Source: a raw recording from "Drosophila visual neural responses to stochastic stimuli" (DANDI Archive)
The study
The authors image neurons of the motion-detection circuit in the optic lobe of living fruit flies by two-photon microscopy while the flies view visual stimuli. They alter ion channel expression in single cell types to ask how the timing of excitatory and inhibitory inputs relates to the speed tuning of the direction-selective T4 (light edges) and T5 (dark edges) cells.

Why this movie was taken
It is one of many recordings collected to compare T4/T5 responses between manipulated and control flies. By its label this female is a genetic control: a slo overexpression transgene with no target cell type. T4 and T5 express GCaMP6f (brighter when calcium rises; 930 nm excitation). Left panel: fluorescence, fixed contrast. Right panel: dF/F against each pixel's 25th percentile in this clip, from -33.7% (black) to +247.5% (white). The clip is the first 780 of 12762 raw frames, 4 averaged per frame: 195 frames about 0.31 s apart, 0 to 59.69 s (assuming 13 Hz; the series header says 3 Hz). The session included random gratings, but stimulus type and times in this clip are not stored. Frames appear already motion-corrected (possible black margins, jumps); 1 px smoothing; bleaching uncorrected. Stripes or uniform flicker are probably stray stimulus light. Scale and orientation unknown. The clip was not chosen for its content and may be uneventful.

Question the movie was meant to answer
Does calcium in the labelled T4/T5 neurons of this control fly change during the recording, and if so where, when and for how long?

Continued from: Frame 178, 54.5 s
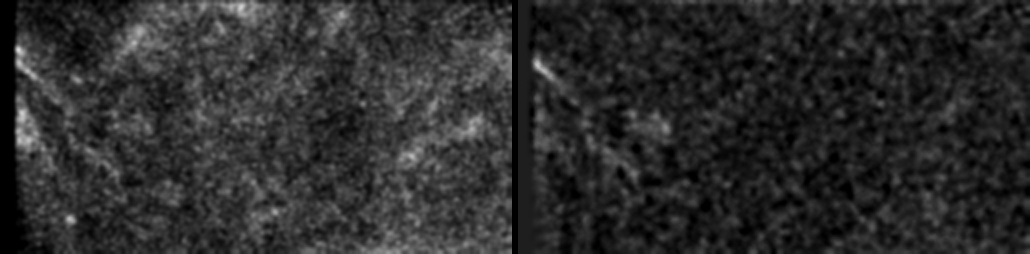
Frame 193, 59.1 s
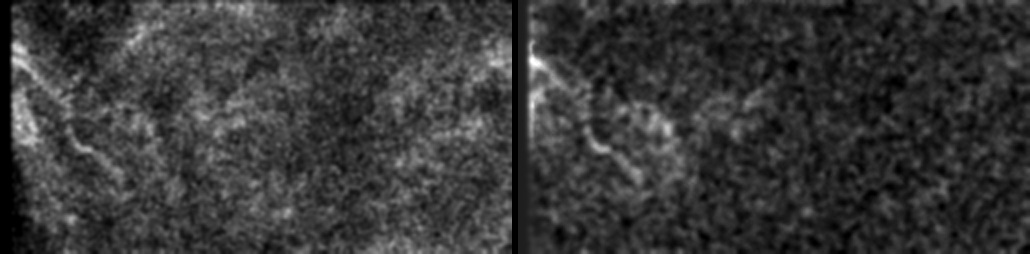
The T4/T5 processes stay at rest until 56.6 s, then a weak, broad rise appears across the middle neuropil. It is clear by 56.9 s, and at 57.5 s several patches there are raised in both GCaMP6f fluorescence and dF/F, with only a faint spot near the far band. By 58.5 s the part toward the far band has cleared, leaving a smaller patch that is still weakly raised at 59.1 s.

The background steps up evenly at 56.6–57.2 s, as it did at about 8 and 32 s, and the same middle neuropil rose each time. Stray light would lift all tissue equally, so a weak response to the screen brightening is likely. In another control fly a neurite and its puncta light up after all three steps, which supports a visual cause. The far band does not fire strongly, so no third inward sweep begins here.

The puncta beside the marginal neurite never quite reach baseline and strengthen again as that neurite and the displaced tissue edge sharpen. Their timing after the step makes activity more plausible than it was at 52 s, although focus drift may add to it. The clear calcium responses remain the ordered sequences and local bursts, separated by rest.

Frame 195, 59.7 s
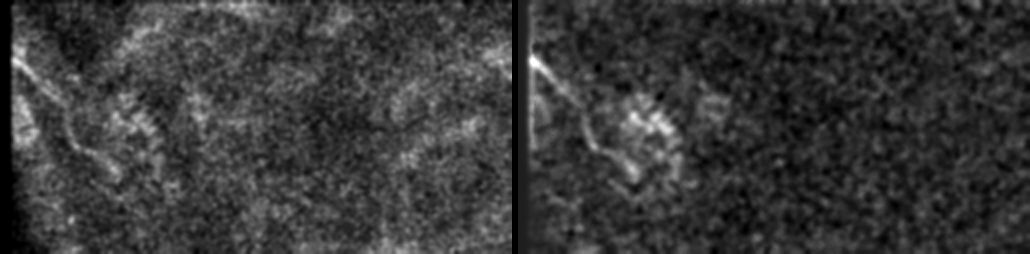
The T4/T5 population ends the clip with most processes at rest while the puncta beside the marginal neurite grow brighter. From 59.1 to 59.7 s that cluster rises in both GCaMP6f fluorescence and dF/F and resolves into several grains, possibly boutons or dendritic branchlets. The middle-neuropil patch loses its farther part, leaving a weak remnant next to the cluster. Activity may therefore be shifting toward the near margin, as if the next neighbouring cells were being depolarized, but this is weaker and slower than the clear sweeps.

This cluster is the site that peaked at 35.1 s, as an inward sweep ended, so it can respond to whatever drove that sweep. Calcium entry is therefore a reasonable reading now, about three seconds after the background stepped up. Drift into focus remains possible, because the marginal neurite becomes continuous along its kinked path and the displaced tissue edge stays bright. The far band shows only a short segment at 59.4 s that is gone by 59.7 s, while GCaMP6f still outlines it at baseline. The clip stops with the puncta still raised, so their full duration is unknown.

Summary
T4 and T5 neurons combine excitatory and inhibitory inputs arriving at different times, so motion in a preferred direction depolarizes them most and opens calcium channels. In this control most labelled processes rested at baseline, as at 28.6 s, between brief bursts. Two outward sequences ran from the near margin to the far band, at 11.1–13.2 and 23.1–25.5 s. Two inward sweeps followed, from the far band toward the near margin: one at 32.9–35.4 s, reaching mid-neuropil puncta by 34.5 s, and one at 45.2–47.4 s, its front still near the far band at 45.8 s. Each crossing took 2–2.5 s, and most sites stayed above half their peak for only 0.3–0.6 s, so calcium entry was short and removal fast. Two local groups fired in place at 40.3–42.5 s, each for over a second. Weak rises at 49.8–54 s were hard to separate from tissue movement; those near 8.6, 32.3 and 57 s followed even steps in background light. Moving edges exciting neighbouring cells in turn would explain the four sweeps.

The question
Yes, calcium changes, but the movie answers only partly. The strongest evidence is the four ordered sweeps: groups brighten in both GCaMP6f fluorescence and dF/F, then clear as neighbours rise. Frames at 34.5 and 45.8 s catch the inward fronts at different positions. Other control flies, recorded separately, sweep in the same windows and reverse direction at the same point, so the sweeps are almost certainly visually driven. The marginal neurite and its neighbouring puncta, bright at 59.7 s, are less certain because the tissue shifts. Without the stimulus log or layer identity, direction tuning and the slo effect cannot be judged. All durations depend on the assumed 13 Hz; at 3 Hz they would be about four times longer.

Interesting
1. The active region travels outward twice, then inward twice. Different T4/T5 subtypes may be answering opposite motion across a retinotopic map. I am confident of the order and unsure which subtypes fire. Mapping receptive fields, then moving edges both ways with timestamps, would test it.

2. Within each direction the two sweeps start about 12 s apart. Background light, which changes almost equally in bright and dim tissue, steps up a few seconds or less before the first of each pair (about 8 and 32 s) and declines around and after the second; it steps up again near 57 s. My guess is a light edge and then a dark edge in one direction, repeated in the other, so T4 would lead the first and T5 the second. The stimulus log or labelling T4 alone would test this.

3. The marginal neurite and a grainy cluster brighten together after the light steps, as at 59.7 s, and a similar neurite with puncta does so in another control fly. They may be one cell's neurite and arbor with prolonged calcium. I am unsure, because focus drift also occurs. Sparse labelling, a calcium-insensitive red marker and fast volumetric imaging would show whether they connect and whether calcium really rises.

